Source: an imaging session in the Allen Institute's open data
# Inhibitory neurons of visual cortex during a long look at an unchanging picture

A novice mouse ran an experiment on itself. Its task was to lick when a striped pattern turned, but every premature lick postponed the turn, and it licked about once a second. The same motionless stripes therefore stayed on the screen for as long as two and a half minutes.

The inhibitory neurons of its primary visual cortex did not settle down during these waits. Half of them grew more active over tens of seconds, while a small group with strong visual responses faded. The population moved toward the pattern it showed when the screen was blank, yet it kept track of which way the stripes ran. When the mouse was otherwise still, most of these cells also responded to its own licks, on average about as strongly as to the event it was waiting for.

## The circuit and the experiment

Cortical inhibition comes from several families of cells. Parvalbumin cells inhibit the cell bodies of excitatory neurons, and somatostatin cells inhibit their dendrites. VIP cells mainly inhibit other inhibitory cells. Layer 1 has its own sparse population, lying among axons from distant brain regions. These families, and the subtypes within them, follow brain state in different ways (Bugeon et al., 2022, Nature).

In this four-month-old female, the calcium indicator jGCaMP8s was targeted to all inhibitory families at once, so any assignment of a cell to a family below is a guess. Eight planes, 28 to 314 µm deep, were imaged about 11 times a second for an hour. They yielded 362 cells, after removing duplicates between planes and cells near the image border. Activity is given as the percentage rise in fluorescence above baseline (ΔF/F), and differences as points on that scale.

This was an early stage of change-detection training, with stationary gratings and no grey gaps between them. The grating switched between vertical and horizontal 197 times, 15 of them with free water. For 39 minutes the mouse worked. It spoiled 93% of its trials by licking early, but answered 62 of 70 test changes, typically in 0.4 s. Its habitual licking alone would have caught about 46%. Then it quit, took to running, licked only in occasional bouts, and answered 5 of the remaining 112. A grating lasted a median of 22 s while the mouse worked and 8.5 s afterwards.

All measurements come from this one session. Other work is cited by name.

## Half the cells climb as the picture grows old

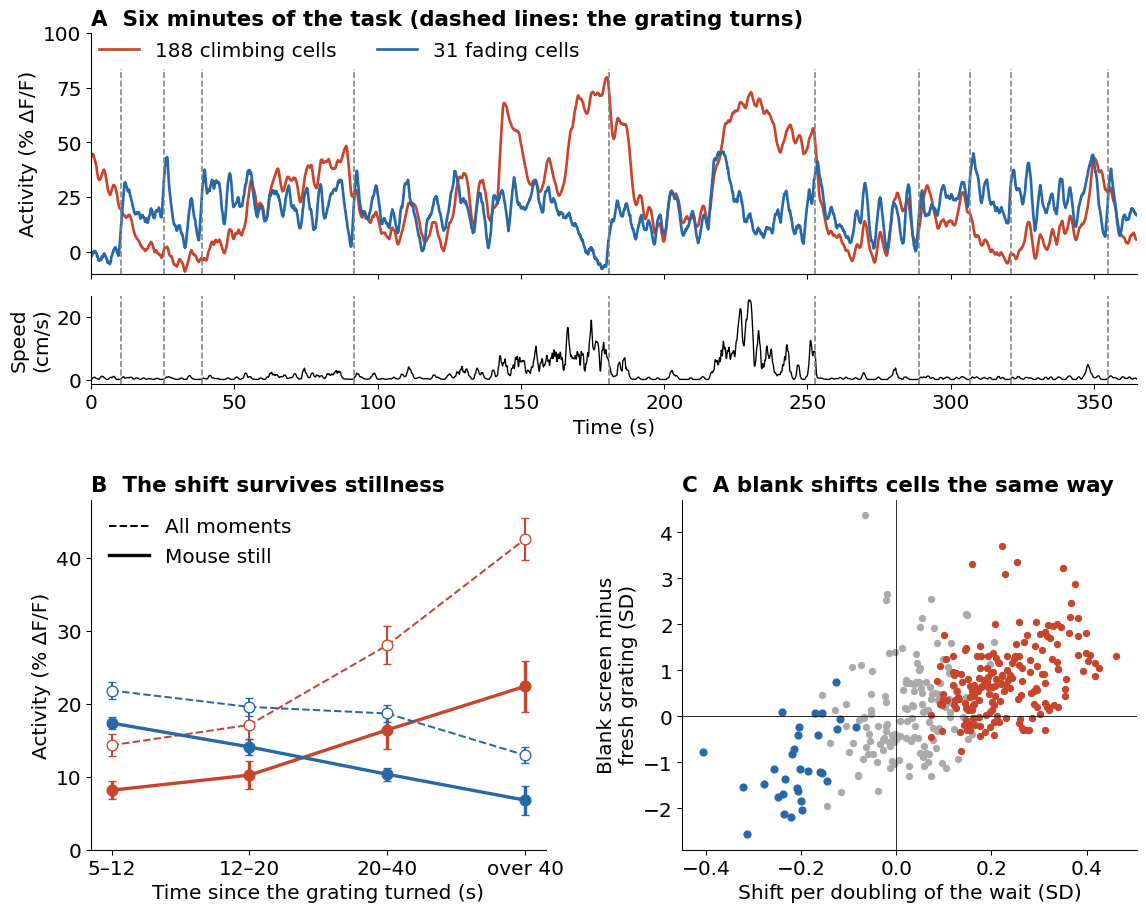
Of the 362 cells, 188 became more active the longer a grating stayed up, beyond what movement and licking explained. Another 31 became less active (up to about 50, depending on the criterion). Call them climbers and faders. While the mouse worked, climbers averaged 14% between 5 and 12 s after a change and 43% once the wait passed 40 s. Faders went from 22% to 13%. Single waits were irregular, with surges and plateaus (panel A). Climbers occurred at every depth, but the rise averaged over all cells was three times steeper in the top three planes than in the bottom three.

Restlessness explains much of this. The mouse moved during 19% of the early seconds of a wait and 55% of the late ones. Movement and licking accounted for half of the population's rise, or two thirds if their slow after-effects are included. The two groups still traded places when the wheel was still: climbers rose from 8% to 22%, and faders fell from 17% to 7% (panel B). The longest such waits came from only nine gratings.

The same cells shifted late in the session. Of 154 climbers identified from the working period alone, 149 also sloped upward after the mouse quit, and 24 of 27 faders sloped downward. But all eight late waits over 20 s arose because it had resumed licking. During gratings with no licks, which lasted 18 s at most, the faders still faded, while the climbers' rise was too weak to be sure of.

A new grating set the climbers back with or without reward. After waits longer than 15 s, their activity dropped following 42 of 50 rewarded changes and 14 of 18 unrewarded ones, by 10 to 14 points on average. The few sham changes, when the picture stayed the same, brought no such drop.

The climbers thus seem to follow the age of the picture, and time since the last reward explained nothing further. Long waits were always of the mouse's own making, however, and the pupil was not available, so mounting arousal or expectation may contribute.

## The shift points toward a blank screen

The faders were strongly visual. A change of grating raised the median fader by 16 points and the median climber by only 2, measured on short trials late in the session. Perhaps the faders lose a visual drive that had been holding the climbers down.

If so, removing the picture should do what waiting does. The recording began and ended with about 20 s without a grating, presumably a blank screen, and the mouse moved during both. Across cells, the effect of each blank correlated with the effect of waiting, at 0.43 for the opening blank and 0.55 for the closing one (panel C combines them). Only 3 of 127 comparable stretches with young gratings reached the lower of those values. The match was incomplete. The opening blank lowered all 31 faders but raised only 105 of the 188 climbers. The closing blank raised 170, but it came seconds after a long wait that had already partly lifted them.

Other work supplies a candidate circuit. Somatostatin cells prefer high contrast, VIP cells prefer low contrast and are often suppressed by strong gratings, and the two inhibit each other (Millman et al., 2020, eLife). Over seconds of a drifting grating, somatostatin responses mostly weaken while VIP and parvalbumin responses grow (Heintz et al., 2022, Nature Communications). In trained mice, VIP cells ramp up between familiar images and when an expected image is omitted (Garrett et al., 2020, eLife).

My guess is that adaptation slowly lowers the effective contrast of a stationary grating. Somatostatin-like faders then weaken and release the climbers. Climbers make up half the population, so they are unlikely to be VIP cells alone. On this account, a ramp that looks like anticipation can arise without any clock.

## After a common burst, the cells hold the orientation

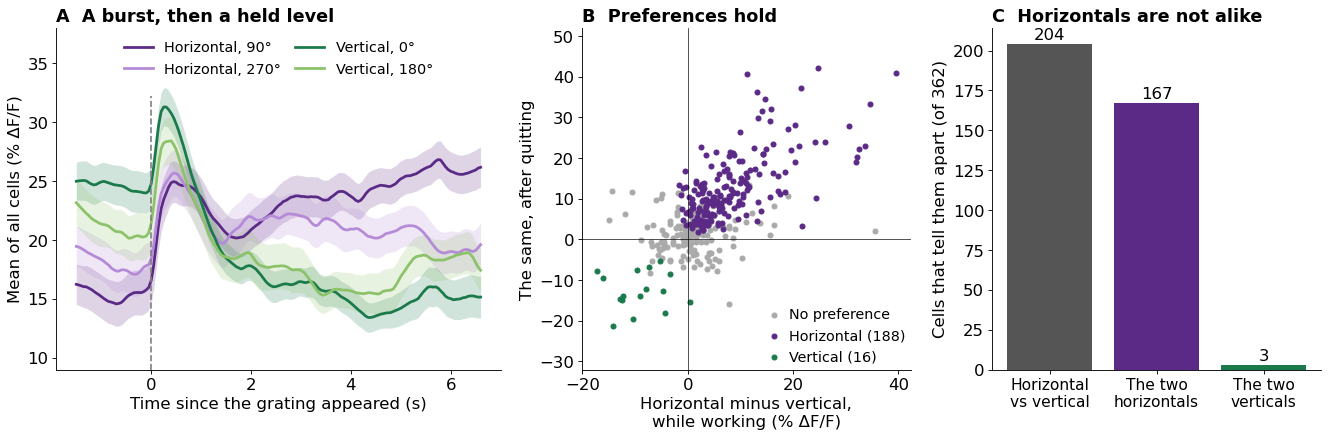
Each turn of the grating produced a burst that began within a tenth of a second and was over in about a second and a half. It raised 262 cells (72%) and lowered 10. Most of the excited cells, 219, responded to turns in both directions. The burst recruited 58% of cells in the top three planes and 84% in the bottom three, where it was twice as large (11 points against 5). That gradient could reflect drive from the thalamus and layer 4 below, or a changing mix of families with depth.

The cells then settled at a level that depended on what remained on the screen (panel A). Between 4 and 6.5 s after a change, 204 cells distinguished the orientations, and they were lopsided: 188 favoured horizontal and 16 vertical. The match with the number of climbers is a coincidence, and the two sets overlapped only at chance. The whole population averaged 23% under horizontal stripes and 16% under vertical ones.

The bias appeared at every depth, in both the still and the running mouse. The surrounding mesh of inhibitory fibres shared it, but subtracting that glow in full still left 154 horizontal cells against 28 vertical.

Preferences were stable. All 72 cells with a clear preference during the working period leaned the same way after the mouse quit, and the strength of preference correlated at 0.67 across all cells (panel B). The population pattern from the working period identified 119 of the 122 later gratings. Orientation could also still be read correctly from all 15 gratings tested at 45 to 50 s of age. This limits the comparison with a blank screen: the balance among the cells shifts, but the picture does not disappear.

Many inhibitory cells are thought to pool input from excitatory neighbours with mixed preferences. Pooling would cancel individual preferences and leave whatever bias the neighbourhood shares, which could explain why so many cells lean the same way.

## Two horizontal gratings look different, two vertical ones nearly alike

Each orientation came in two versions, rotated 180° from each other. For stationary stripes this should only move the light and dark bars. Yet 167 cells distinguished the two horizontal versions, 145 of them favouring the same one. Only 3 cells distinguished the two vertical versions, on an equal amount of data (panel C). The population as a whole identified the horizontal version 96% of the time and the vertical version 78% of the time, where guessing would give about 60%.

Much of the horizontal bias therefore belonged to one particular picture. The favoured version raised 221 cells above their level for vertical stripes, and the other raised 72. The preference for a version was also less stable than the preference for an orientation, correlating at 0.36 between the two parts of the session.

Eye movements offer an explanation, though they were not measured here. Head-fixed mice move their eyes mainly sideways (Meyer et al., 2020, Current Biology). A sideways shift carries vertical bars across the retina and scrambles their position, but slides along horizontal bars and leaves them in place. This small patch of cortex could then spend the hour facing a particular bar or edge whenever the stripes were horizontal. Alternatively, the two vertical versions may simply have looked alike at the spot it views.

Two observations fit eye movements. Faders declined more slowly under vertical stripes, by 4 points per doubling of the wait against 7, as if those stripes were being refreshed, though they also started lower. And vertical-preferring cells responded more to the mouse's licks and fidgets under vertical stripes (11 points against 7), while horizontal-preferring cells showed no matching advantage under theirs. One observation does not fit: climbers rose equally fast under both orientations.

## In a still mouse, a fruitless lick rivals the stimulus

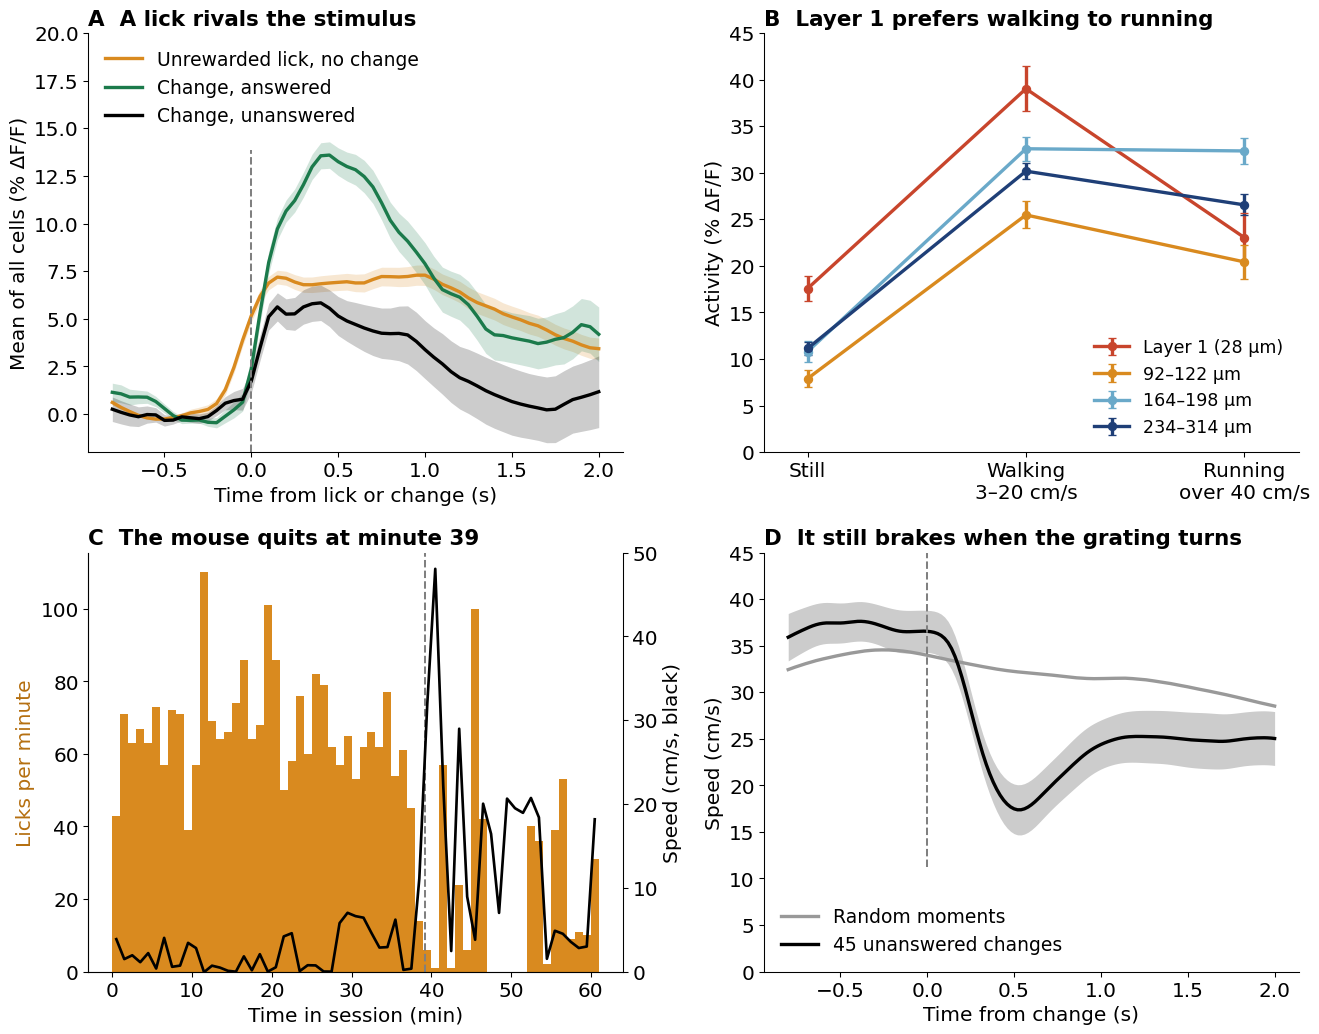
On 246 occasions the mouse, otherwise nearly still, began licking with no change on the screen and no water. These licks raised 313 cells (86%) and lowered 5. The mean rise was 6.9 points, close to the 7.6 produced by an average change of grating. It began about 0.15 s before the tongue touched the spout (panel A). When the mouse was already moving, about 200 such licks produced no average rise, whereas a change of grating still added 6 to 7 points.

Licks from rest usually came with a twitch of the wheel, and the 13 without one gave half the response. The signal therefore probably reflects the step from rest into action and its accompanying arousal, carried by motor or neuromodulatory inputs. Movement of the brain under the microscope is an unlikely main cause, since the rise had the same sign in nearly all cells and lasted over a second.

This signal can imitate more interesting ones. Activity sank by 7 points in the three seconds before an answered change, as though the cells saw it coming. But changes came only when the mouse paused its licking, and activity sank just as far in 113 pauses that ended in no change.

Likewise, answered changes left more activity around the time of drinking than unanswered ones, but an ordinary lick response was enough to cover the difference. VIP cells are known to respond to reward across the cortex (Szadai et al., 2022, eLife). Such a signal may exist in a minority here, but the population average does not require it.

## Layer 1 prefers walking to running

Locomotion raised 309 cells and lowered 14. Movement and licking were the largest measured influence on the population. They uniquely predicted 21% of the median cell's second-to-second variance, against 4% for the identity of the grating and 1% for its age. Age matters mostly in the rare long waits.

Faster did not mean more active (panel B). After the mouse quit, cells at 164 to 198 µm averaged 11% at rest, 33% during walking and 32% during runs above 40 cm/s. Layer 1 cells, those of the top plane, averaged 18%, 39% and 23%, so a fast run brought them most of the way back to their resting level. Of these 39 cells, 18 were reliably less active in running than in walking, and 2 were more active. A smaller share of deeper cells, about three in ten, also dropped.

This mouse walked in fits and starts and ran smoothly. Layer 1 may follow the starting and adjusting of movement, reported by long-range inputs, more than speed itself. Alternatively, other inhibitory cells recruited by running may suppress it. The background was also 1 to 3% dimmer in running than in walking, so blood flow or tissue displacement could contribute, although the layer 1 drop survived full subtraction of that background.

## The mouse stops answering but keeps seeing

By its licks, the mouse missed nearly every change in the last 21 minutes (panel C). Its legs told a different story. It slowed down after all 45 unanswered changes that arrived while it was running, from 37 to 19 cm/s on average, beginning about 0.15 s after the turn (panel D). At random moments during running, speed fell only from 35 to 33 cm/s.

The inhibitory cells kept registering the changes too. Unanswered changes excited 209 cells, in much the same pattern as answered ones (correlation 0.75). The burst was smaller, however. With the mouse standing still beforehand, its first 0.2 s reached 4.9 points, against 8.4 for answered changes, and the lick that followed explained little of that gap. Engagement may amplify the burst, but answered changes also came earlier in the hour and after longer waits, so this session cannot isolate the cause.

Ongoing activity showed little sign of a separate disengaged state. Once movement and the picture were known, knowing whether the mouse had quit added almost nothing for the median cell. The likeliest reading is that the failure lay in motivation, since the mouse also left 8 of 10 free drops untouched for at least three seconds. The braking could be a learned preparation to lick or an orienting reflex that bypasses cortex.

## Unusual cells, and cells that seemed to see nothing

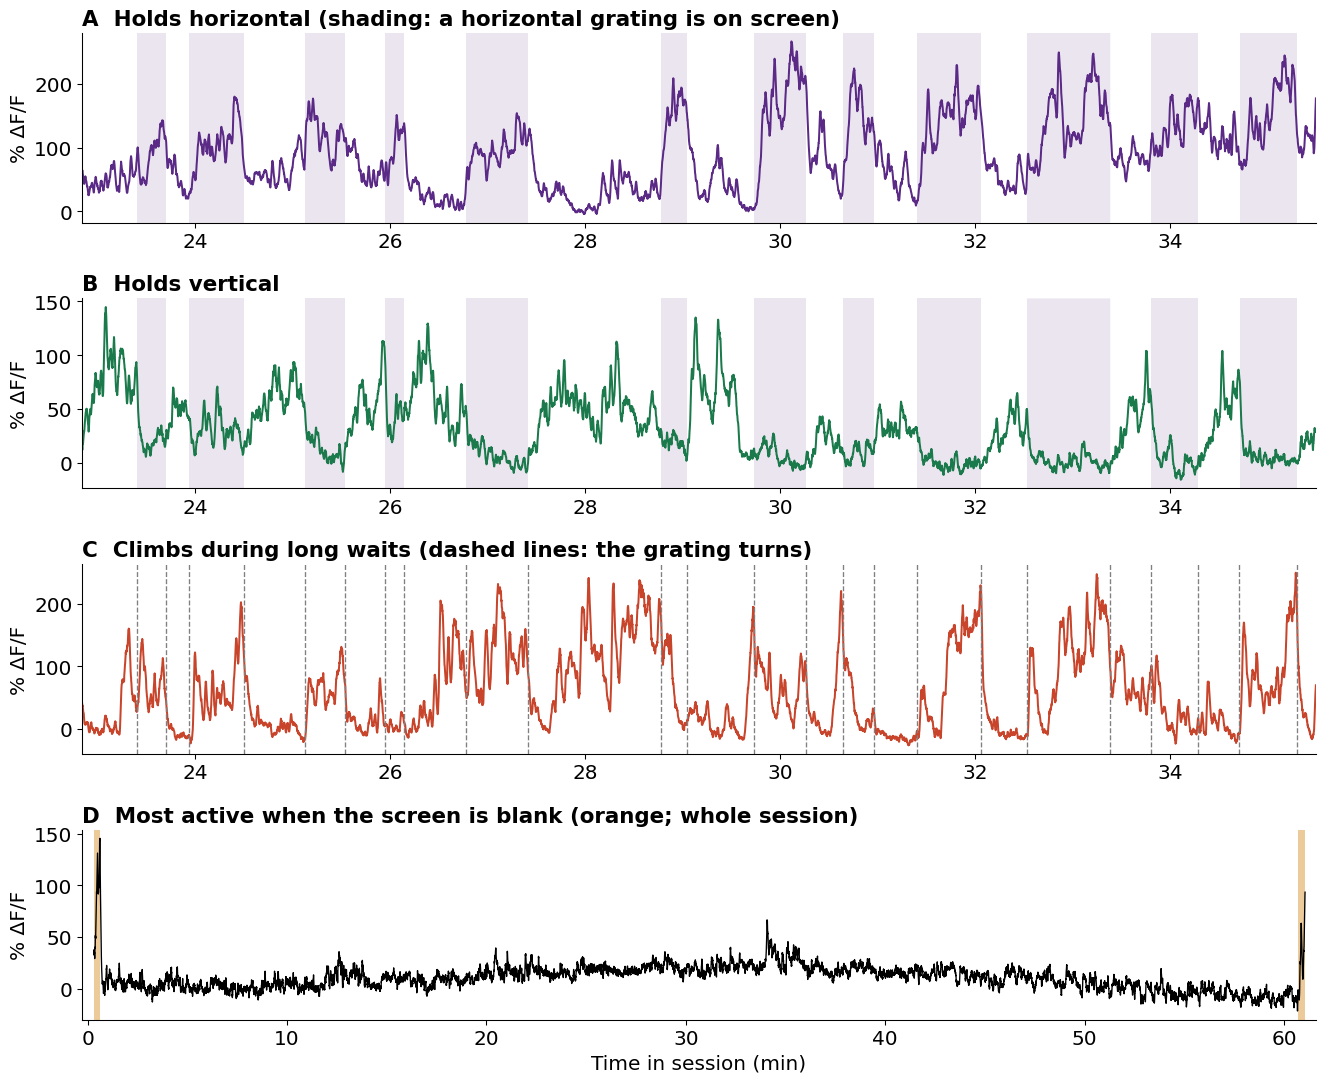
Some of the most distinctive cells lay in the top plane. One behaved like a slow switch for horizontal stripes, averaging 83% about five seconds into them and 39% under vertical ones, with almost no burst at the change (panel A). A neighbour 48 µm away did the opposite, at 12% and 25%, and was one of the few cells that locomotion slightly suppressed (panel B). A third was an extreme climber, going from 30% early in a wait to 113% beyond 40 s (panel C). Layer 1 thus carries lasting, cell-specific visual signals alongside its response to movement.

A fourth cell was nearly quiet for the whole hour of gratings, apart from a slowly drifting baseline and one episode near minute 34. It came alive in the two blank periods, averaging 89% and 36% (panel D). All four gratings appear to suppress it. It did not climb during long waits, so for this cell an old picture never became a blank one.

Only 29 cells showed neither a prompt response to the change nor a preference among the gratings, and 19 of them lay in the top three planes. They were not silent: 28 followed movement or licking, and 27 were climbers. Nor were they blind to the picture, since about half sank reliably a few seconds after a change. They may be cells that a fresh grating slowly suppresses. No cell was indifferent to everything measured, although truly silent cells could have escaped detection.

